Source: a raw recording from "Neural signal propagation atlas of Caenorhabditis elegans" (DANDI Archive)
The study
The authors activate head neurons one at a time with a cell-sized two-photon spot, usually about every 30 s, while imaging calcium across the head, to map how activity passes between neurons and compare this with the anatomical wiring.

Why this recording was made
It is one of 113 wild-type-background recordings, with mostly randomly selected targets; nobody chose it for what it shows, so it may be uneventful. The animal is an immobilized, awake L4 larva (strain AML462) with nuclear GCaMP6s (brighter = more calcium) and the light-activated actuator GUR-3/PRDX-2 in its neurons. Left: fluorescence; small spots are neuronal nuclei, much larger blobs probably are not neurons. Right: dF/F against the first 7 s, orange up, blue down, saturating at +/-100%, each frame averaged with the one before. A ring marks the aim from 3 s before a pulse, red during it. Pulses: AVG, 7.3-7.8 s (52% from left, 54% from top of each panel); an unidentified neuron, 38.1-38.6 s (43%, 30%). Spinning-disk maximum projections of about 25 planes, 2 volumes/s, 0-58.99 s; depth is lost. No motion or bleaching correction: movement gives paired orange and blue edges, and a flash only during a pulse may be laser artefact. Scale not recorded; the view may be rotated or mirrored.

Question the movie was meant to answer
Does calcium change in the targeted neuron or in other neurons after each pulse, and if so where, when and in which direction?

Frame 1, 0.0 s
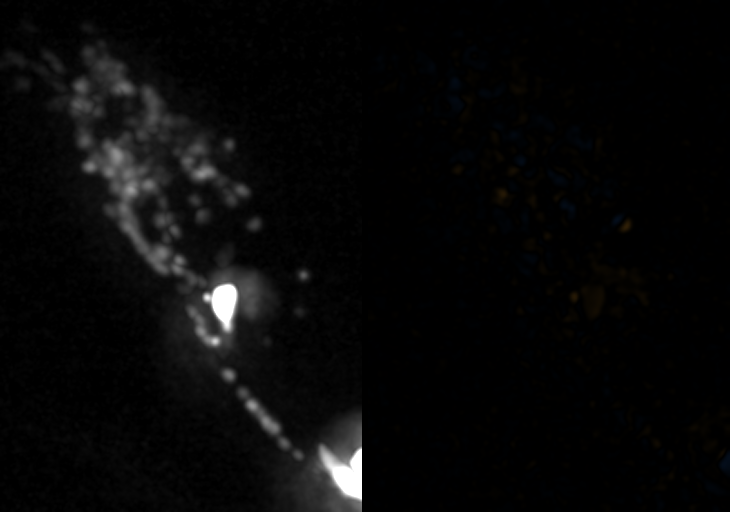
The worm's head neurons are in their unstimulated baseline state. Their nuclei crowd into the ganglia around the pharynx and nerve ring, and the chain of nuclei trailing toward the body is probably the retrovesicular ganglion continuing into the ventral cord, where motor neurons lie in a row. The two very bright large bodies are probably not neurons; coelomocytes are one possibility.

*C. elegans* neurons mostly use graded potentials and communicate through chemical synapses, gap junctions and neuropeptides. Depolarization generally raises calcium, which nuclear GCaMP6s reports as a smoothed, delayed copy of activity in the cell. GUR-3/PRDX-2 lets a focused light pulse excite one chosen cell. The first will be AVG, a ventral cord interneuron known as the pioneer of the right cord tract; its aim point falls where the posterior ganglia narrow toward the cord, as expected. Calcium changes in other neurons would suggest how its signal spreads, though an awake worm also has spontaneous activity.

At present most nuclei sit close to their baseline, with faint, scattered increases and decreases and no coordinated rise. One slightly stronger spot in the ganglia may be a small spontaneous fluctuation. The paired gain and loss at an isolated nucleus indicates slight displacement rather than calcium entry.

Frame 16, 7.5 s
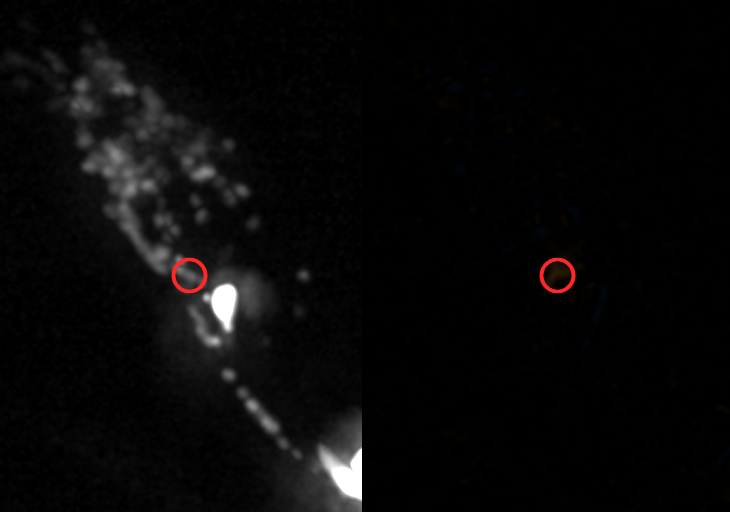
AVG is now receiving its light pulse, and the first hint of a response is confined to its own position: a weak fluorescence gain has appeared inside the aim point, where there was none in the seconds before. GUR-3/PRDX-2 should be opening a depolarizing, probably cation-carrying pathway that lets calcium rise in the cell and then its nucleus. Only a fraction of a second has passed, so this could be early calcium entry, but stray laser light could look the same; a rise that outlasts the pulse would argue for calcium.

No other neuron shows a convincing change, so there is no sign yet that AVG's signal has spread. A few nuclei in the neighbouring ganglion were slightly raised before the pulse and have since faded, so AVG cannot have caused that. The stronger spot I suggested might be spontaneous activity at the start was gone within a second, making brief movement or noise at least as likely.

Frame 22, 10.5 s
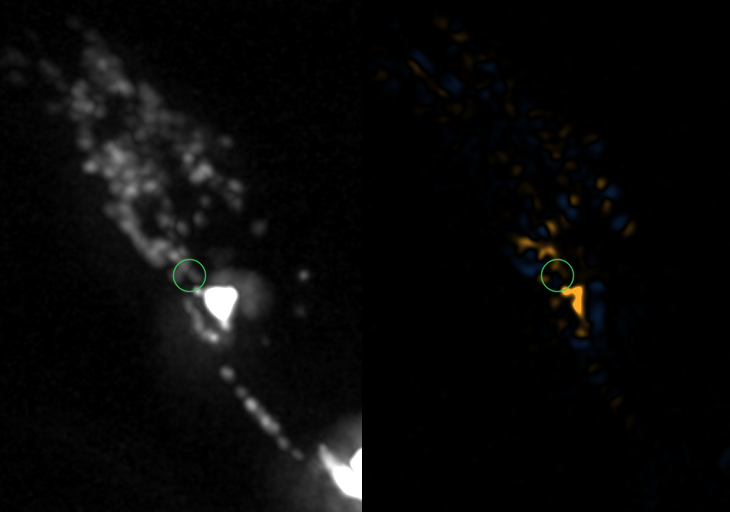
AVG's light-locked glow is brief, but a fainter gain then returns at its position before the animal moves. The glow is confined to the single volume that overlaps the pulse and is back to baseline half a second later; its persistence in the difference image comes from averaging with the frame before. This fits scattered laser light better than calcium in AVG's nucleus, which should decay more slowly. At 9.5-10.0 s, about two seconds after the pulse, one or two small spots inside the ring are slightly brighter than in any frame before the pulse. This is close to the noise, but could be the start of a slow calcium rise. No other neuron rises convincingly.

The animal then moves abruptly, within about half a second. Nuclei across the head show paired gains and losses, and the large body changes position and outline, so its strong gain is displacement, not calcium entry. The ganglia shift more than the cord behind, and an isolated nucleus nearby stays almost still, so the tissue is deforming rather than sliding as a whole. Contraction of body-wall or pharyngeal muscle is a likely cause; one twitch about three seconds after the pulse cannot be attributed to AVG. Calcium changes are now hard to judge.

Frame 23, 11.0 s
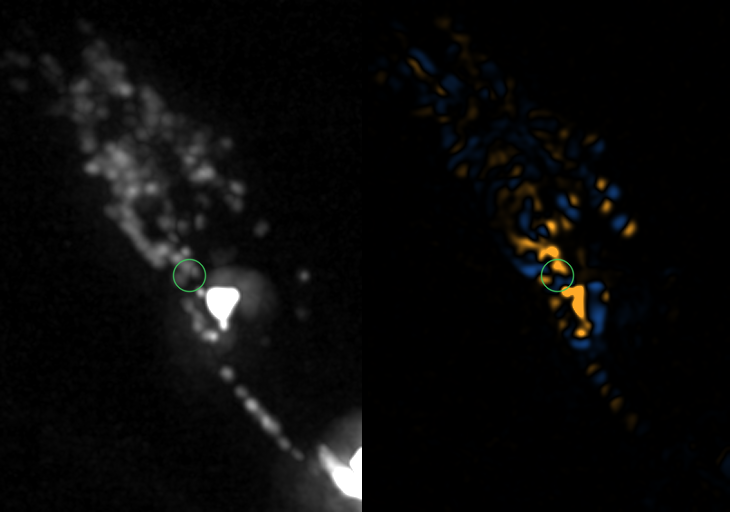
The worm is holding its new posture rather than springing back. The paired gains and losses stay in the same places and deepen, through the posterior ganglia and around the large body. Part of that deepening is expected, because the previous difference image still included the frame before the twitch. Displacement now also shows more clearly in the mid-ganglia and the first cord neurons, while the isolated nucleus beside the large body remains nearly still. This fits continued local deformation, probably from muscle that has contracted and stayed shortened, or relaxed into a new resting length; the muscle itself is unlabelled.

The stronger gain at the edge of AVG's ring lies beside a loss, as expected of a nucleus that has shifted within it. The displaced nucleus also looks somewhat brighter than AVG's nucleus did at rest, so a calcium rise starting under the movement cannot be excluded, although overlap with another nucleus in the projection could look the same. No other neuron shows a rise separable from this movement, so spread from AVG remains unsupported, and weak calcium changes could now be hidden.

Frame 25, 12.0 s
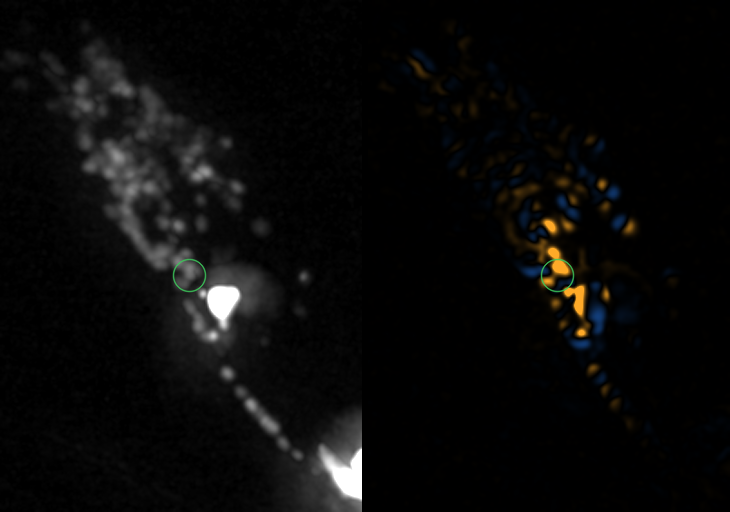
The animal's head is partly settling back, while a few nuclei around AVG's position now stand out from the movement. Across the anterior and middle ganglia the paired gains and losses fade over the second, suggesting that the tissue there is easing back toward its earlier position. The nuclei near the large non-neuronal body and the first cord neurons stay displaced, so the relaxation is uneven.

Just anterior to the large body, the gain at the edge of AVG's ring grows steadily, and two nearby nuclei in the ganglion also stay strong or strengthen, without matching growth in the neighbouring losses. Followed to its displaced position, the nucleus in the ring is now about twice as bright as at rest. Calcium is therefore probably rising in AVG or a close neighbour, beginning some 3 to 4 s after the pulse. The climb runs through the twitch, and nuclei sliding out from behind others in the projection could produce part of the gain. Persistence after the tissue settles would favour calcium.

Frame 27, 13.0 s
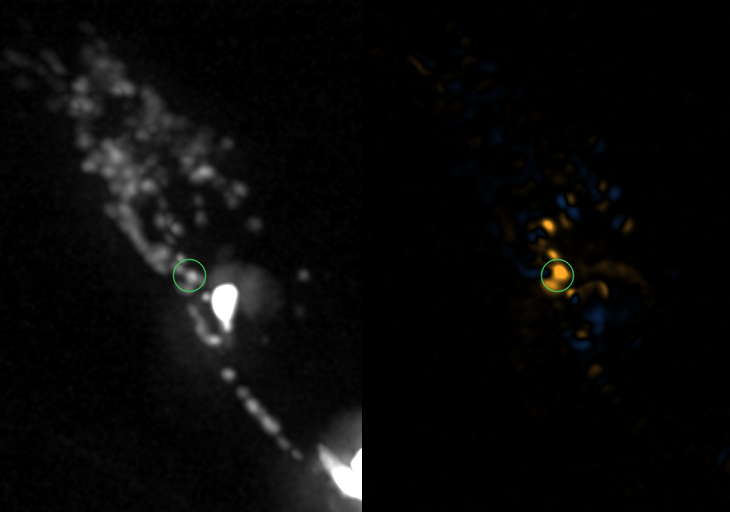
Calcium is probably rising in AVG or a close neighbour, because the gain at its aim point survives as the animal settles back. Between 12.5 and 13.0 s the paired gains and losses fade through the ganglia and cord, and the large body's strong gain shrinks to a thin rim, as expected of relaxing tissue. Over the same step the gain in AVG's ring broadens to fill most of it with little matching loss, and the nucleus there reaches about three times its resting brightness.

This continues the climb that began near 11 s, during the twitch and 3 to 4 s after the pulse. It could be a slow response to GUR-3/PRDX-2, or activity linked to the movement or arising spontaneously; order alone cannot decide. A nucleus newly exposed in the projection could still contribute, since the large body has not regained its original shape.

The two nuclei just anterior weaken as the tissue settles, so their earlier gains were probably largely displacement. Spread from AVG remains unsupported.

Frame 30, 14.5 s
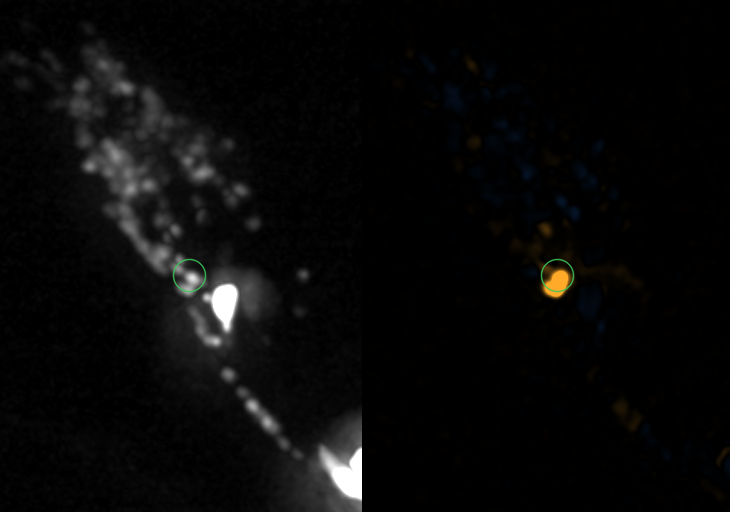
Calcium is now clearly rising in two neurons at AVG's position. The animal has almost settled by 14.0 s, with most paired gains and losses gone, yet the gain at the aim point strengthens until it saturates, and both nuclei reach about four times their resting fluorescence. That meets the persistence test and makes displacement or a newly exposed nucleus unlikely.

The gain has two touching lobes, one inside the ring and one crossing its posterior edge, so two adjacent nuclei are probably active. The lobe inside the ring lies nearest the aim and is the better candidate for AVG, with the other perhaps a retrovesicular ganglion neighbour, but either could be the target. They brighten together, so this could be electrical or synaptic coupling, a shared input or light reaching both cells. A third nucleus, at the anterior edge of the ring, is raised by about half. The onset, seconds after the pulse and during the twitch, still leaves the cause open.

Elsewhere, a few cord nuclei show a faint gain by 14.5 s, and weak losses are scattered through the anterior ganglia; both are too small to call spread.

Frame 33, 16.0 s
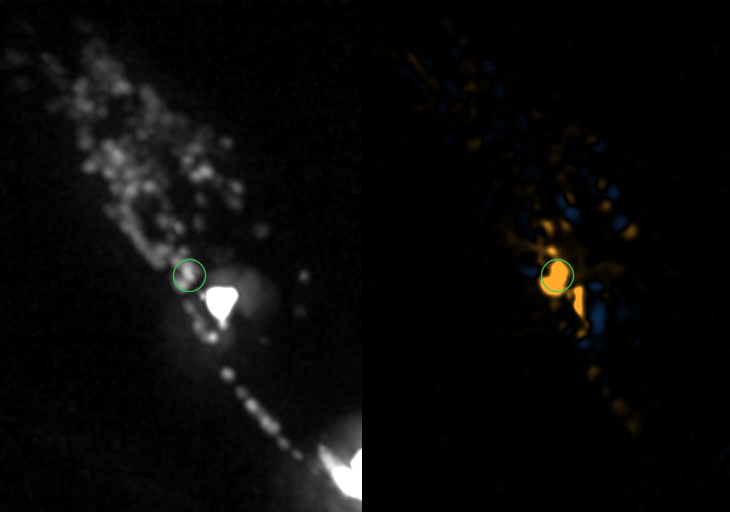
Calcium stays high in the paired neurons at AVG's position while the animal lies still, and then the head twitches again. From 14.5 to 15.5 s, the two-lobed gain keeps its shape and stays saturated as the surrounding tissue settles further, so this is sustained calcium about seven to eight seconds after the pulse, though saturation hides whether it is still climbing. The weak losses in the anterior ganglia fade over the same second, so they give little support for inhibition there.

At 16.0 s, paired gains and losses return through the middle and posterior ganglia, and the large non-neuronal body broadens and shifts. The active pair moves anteriorly with the tissue, so its gain now filling the ring is displacement added to calcium. The new spots just anterior to it are probably displaced nuclei too, not recruited neurons.

This twitch begins with the pair already active, whereas the first preceded the clear rise; activity and movement may be linked, but two twitches cannot show which drives which.

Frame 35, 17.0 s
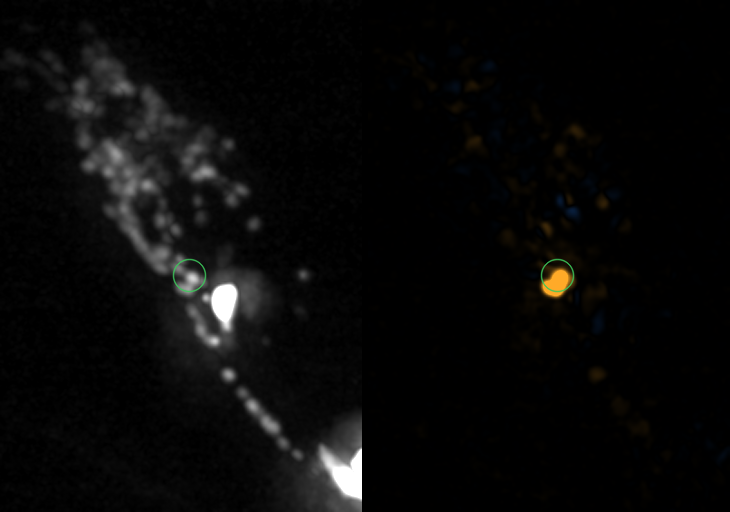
The head relaxes from its second twitch almost at once, while calcium stays high in the paired neurons at AVG's position. The large non-neuronal body is already back to its narrower shape by 16.5 s, so this deformation lasted about half a second, unlike the first, which was held for longer. The paired gains and losses still present at 16.5 s are mostly carried over by averaging with the frame before, and they have largely gone by 17.0 s.

The spots just anterior to the pair fade with the movement, supporting displacement rather than recruited neurons. The pair instead returns to its earlier place with its saturated two-lobed gain, nearly ten seconds after the pulse. Such persistence fits continued depolarization or slow calcium clearance from the nuclei.

The first few cord nuclei keep a faint gain with little matching loss. A weak calcium rise there is possible, but incomplete return of the tissue could look similar, so spread remains unproven.

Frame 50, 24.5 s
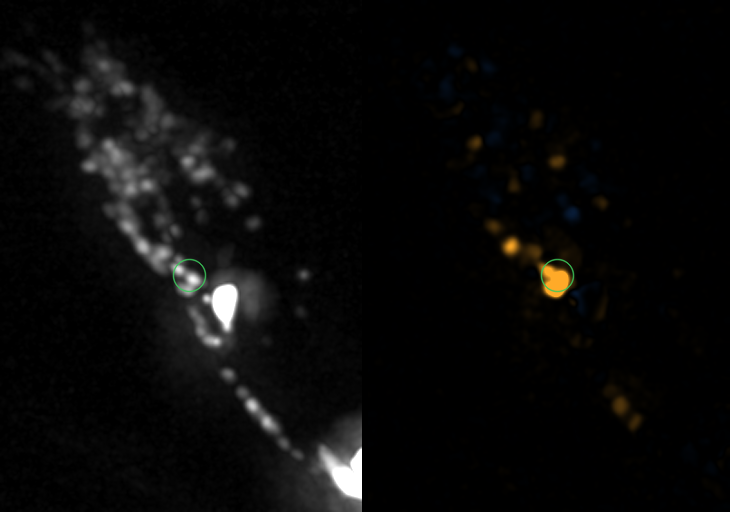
Calcium activity is now appearing in more neurons, near AVG's position and farther forward, while the animal lies still. The original pair holds its plateau 17 s after the pulse. The third nucleus, at the anterior side of the ring, has been modestly raised since about 14 s; it climbs from about 18-19 s and is at two to three times baseline by 24.5 s. Farther anterior, another ganglion nucleus starts to rise near 18 s and has doubled by 24.5 s, with weaker gains in its neighbours. Two nuclei in the middle ganglia gain roughly half as much. No matching losses accompany these gains, so calcium entry is more likely than displacement.

Most of this recruitment comes 10 s or more after the pulse and several seconds after the pair. Slow synaptic, electrical or peptide signalling from the pair could cause it, but so could a shared spontaneous change in network state, and the distance of some of these cells favours neither. AVG's causal role remains unproven.

Two cord nuclei, probably motor neurons, show a weak, fluctuating gain. One mid-ganglion nucleus has been dimming since about the first twitch and has lost some 40% of its signal without a paired gain, probably a genuine calcium decrease.

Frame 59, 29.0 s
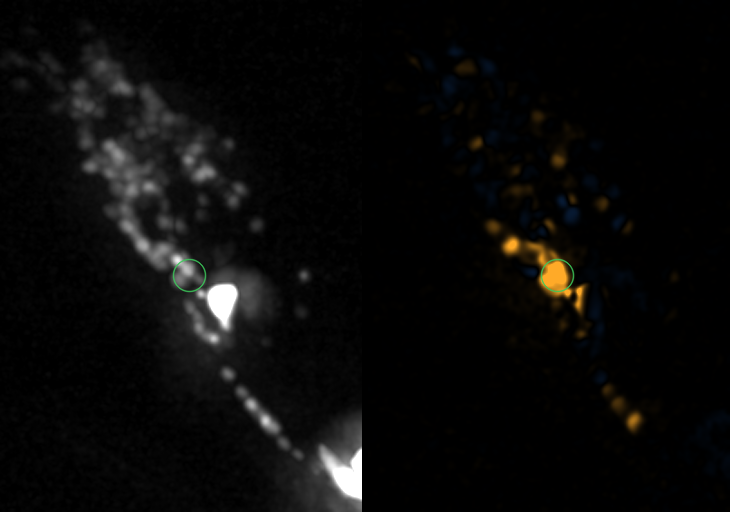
The active network approaches its peak, and then the head twitches a third time. From 24.5 to 28.0 s the pair at AVG's position holds its plateau, about 20 s after the pulse, while the third nucleus beside it goes on climbing to about three times baseline. The anterior ganglion nucleus rises from about double to more than two and a half times baseline, and its immediate neighbours gain roughly half to three quarters. Recruitment in the ganglion thus continued for several seconds after the pair had levelled, which fits a lasting change in network state or slow signalling better than a brief relayed signal.

Two cord nuclei, probably motor neurons, brighten by more than half before the twitch while staying in place, so a real calcium rise there is now more likely than incomplete tissue return. The compact loss in the mid-ganglion also persists, supporting a decrease; most other nuclei show no loss, so general bleaching is an unlikely cause.

At 29.0 s the large non-neuronal body shifts and broadens, and the pair moves anteriorly, so the new streaks around them are displacement, not recruited cells. No pulse precedes this twitch closely; spontaneous motor activity is plausible.

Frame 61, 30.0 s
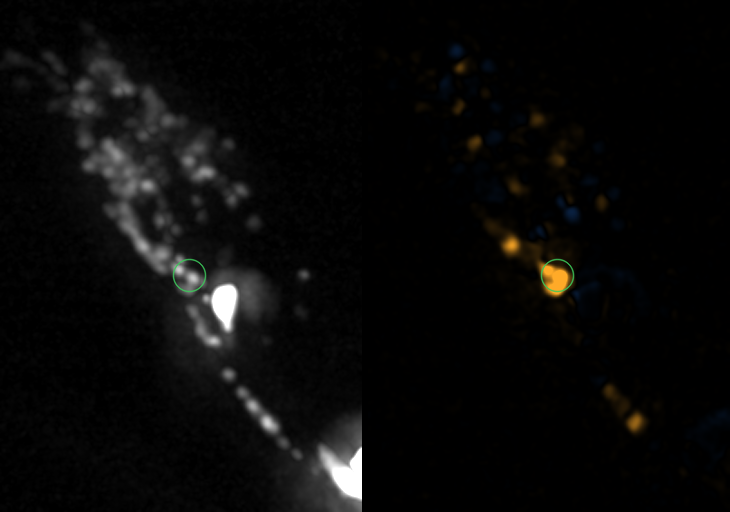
The head relaxes within about a second of its third twitch, and the active neurons come through it with their calcium still raised. The large non-neuronal body is already narrowing at 29.5 s, so this was a brief contraction like the second twitch, unlike the first, which was held. The streaks linking the ring to the anterior ganglion nucleus and those along the large body vanish by 30.0 s, confirming displacement.

The saturated cluster at AVG's position settles back posteriorly and again shows separate lobes. The original pair is about a quarter dimmer than before the twitch, more than 22 s after the pulse, while the nucleus recruited later at the anterior side of the ring is now about as bright as the nucleus inside it. Small residual displacement or a first calcium decline could explain the dimmer pair. The anterior ganglion nucleus stays strong and compact, but its neighbours have fallen back, so their recruitment was modest or fluctuating. The more posterior of the two raised cord nuclei, probably a motor neuron, keeps its gain while the other weakens, and the mid-ganglion loss persists.

The twitch therefore neither ended this activity pattern nor visibly recruited new cells, consistent with a sustained network state, though its link to AVG's pulse remains unproven.

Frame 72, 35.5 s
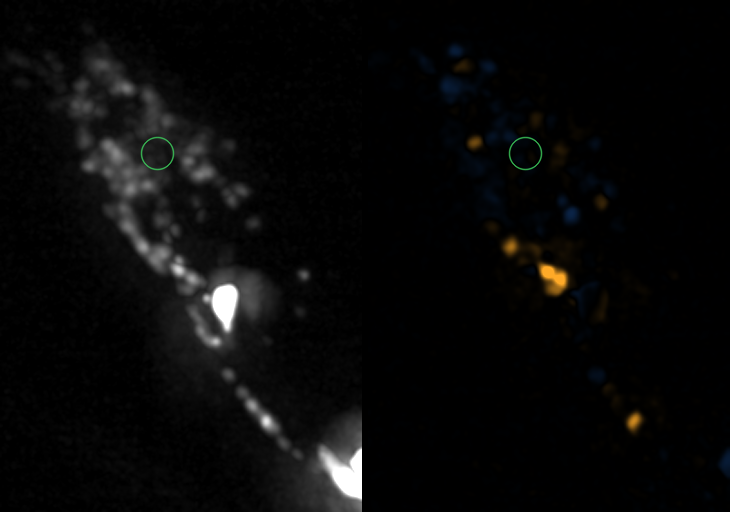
Calcium is falling in the original pair at AVG's position, well before the next pulse, while the nucleus recruited later beside it stays high. Over the interval the gain inside the ring shrinks by about a third and the posterior nucleus loses nearly half, so the cluster narrows and its posterior lobe drops below saturation. The nucleus at the anterior side of the ring holds about three times its baseline. No twitch accompanies this, so falling input or calcium clearance from the pair is plausible. The unequal time courses support separate cells rather than one neuron: the lasting gain here is no longer mainly that of the first responders.

The anterior ganglion nucleus and the probable motor neuron in the cord stay active but fluctuate. The motor neuron reaches about twice its baseline near 33 s, while the ganglion nucleus is somewhat weaker at the end; faint edges on the large non-neuronal body vary with them, so small tissue shifts explain part of this.

The next target, in the mid-ganglia, shows no clear change before its pulse. Weak losses across the anterior ganglia could reflect slight displacement, and the compact mid-ganglion loss persists.

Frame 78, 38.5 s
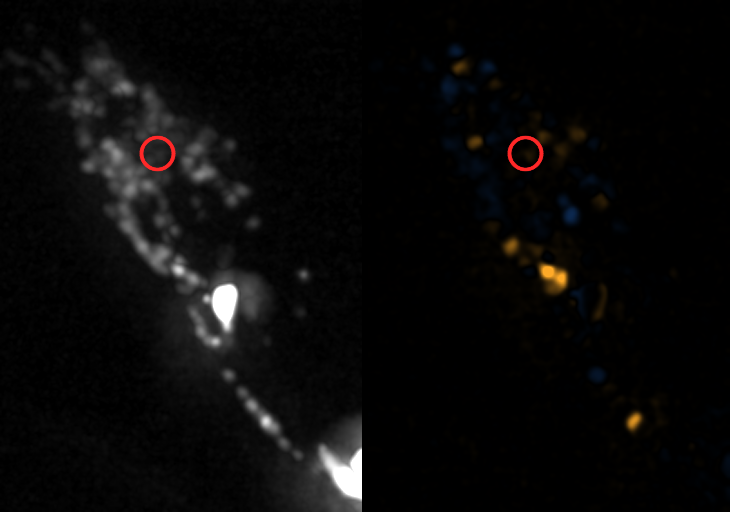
The second targeted neuron is now receiving its pulse, but its calcium has not convincingly risen. GUR-3/PRDX-2 has had under half a second to act, and the aim point holds at most a trace of gain, no stronger than recent flicker and possibly stray laser light. Several nuclei beside it carry gains, but these began between about 35.5 and 37 s, before the pulse, and two of them are already climbing steeply, so they are not evidence of spread from this cell.

The cluster at AVG's position remains active about 31 s after AVG's pulse, but its composition has changed. The nucleus recruited later at its anterior side is still at about three times baseline, whereas the nucleus inside AVG's ring has lost close to half of its peak gain and the posterior member of the original pair most of it. This is a continuing calcium decline in the first responders. The anterior ganglion nucleus weakens a little, and the probable cord motor neuron stays raised.

The weak losses in the anterior ganglia fade around 37 s and return by 38.5 s. That reversal makes bleaching an unlikely main cause; small tissue shifts fit better. The compact mid-ganglion loss persists throughout, so it may be a separate, genuine decrease.

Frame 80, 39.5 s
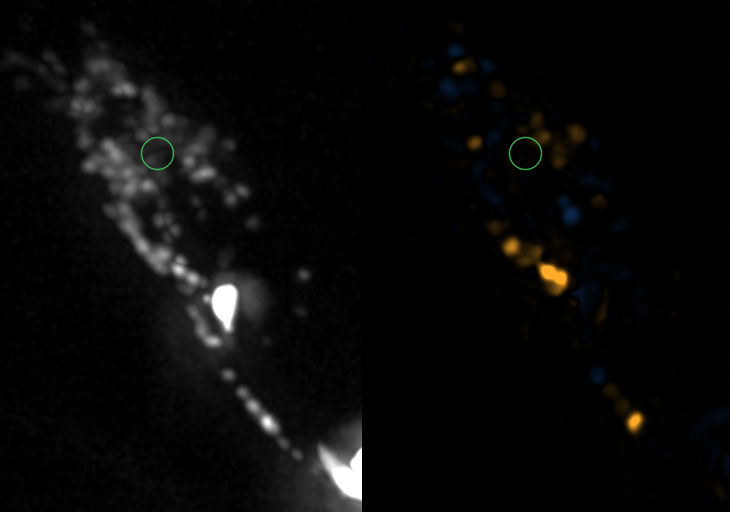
The second target still shows no clear calcium response about a second after its pulse ends. The trace of gain at its aim point is gone by 39.0-39.5 s, so it was probably stray light or flicker. The target may be only weakly driven by GUR-3/PRDX-2, respond slowly as AVG's position did, or lie slightly off the aim.

Two neurons beside it keep brightening and are now at about twice their baseline, but this climb began before the pulse, so it looks like a spontaneous event rather than spread. Over the same second, the lobes at AVG's position merge again in the saturated difference image, the anterior ganglion nucleus and its neighbours brighten slightly, and faint gains appear in cord nuclei next to the probable motor neuron. The large body's edges and the weak anterior losses change too, so a slight tissue shift could explain these small steps.

At AVG's position the brightness now comes mainly from the nucleus recruited later on the anterior side; the original pair remains well below its plateau, so the slow decline there continues beneath the flicker. The compact mid-ganglion loss persists.

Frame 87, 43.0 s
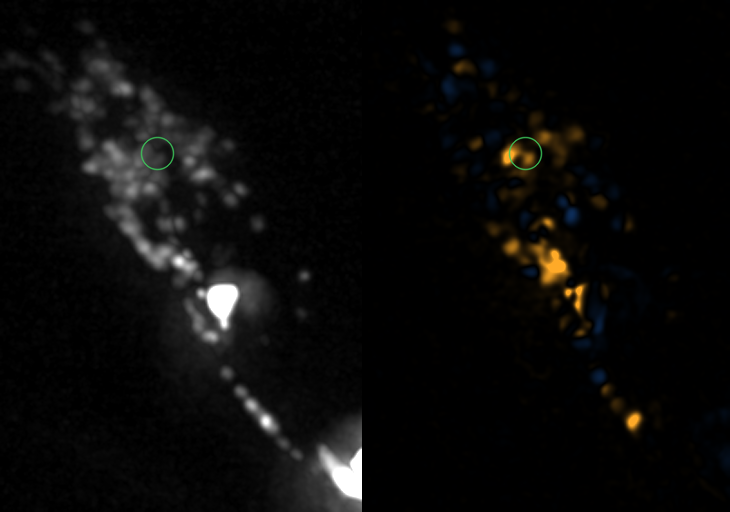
Calcium is now rising at the second target, beginning about 1.5 s after its pulse ended. The first gain, at 40.0 s, is at the ring's edge; a weaker one inside the ring follows within about half a second. By 42.5 s both are distinct spots without clear matching losses, while the tissue stays nearly still, so calcium entry is more likely than displacement or laser light. The edge spot leads and reaches about four times its dim baseline by 41.5-42 s. It is elongated, and its two halves rise at different rates, so it may be two overlapping nuclei. Any of these could be the target, with the others coupled neighbours or cells also reached by light.

This delayed, local rise resembles the one at AVG's position, but here it clearly precedes any twitch. A slow GUR-3/PRDX-2 response is therefore more plausible for both, though spontaneous activity remains possible. Two neighbours that began to brighten before the pulse peak near 41.5-42 s at more than double baseline; since they started first, they do not show spread and may reflect activity that also reaches the target.

At 43.0 s a fourth twitch widens the large non-neuronal body and shifts the still-active AVG cluster anteriorly; the new streaks there are displacement. The second target's gains persist.

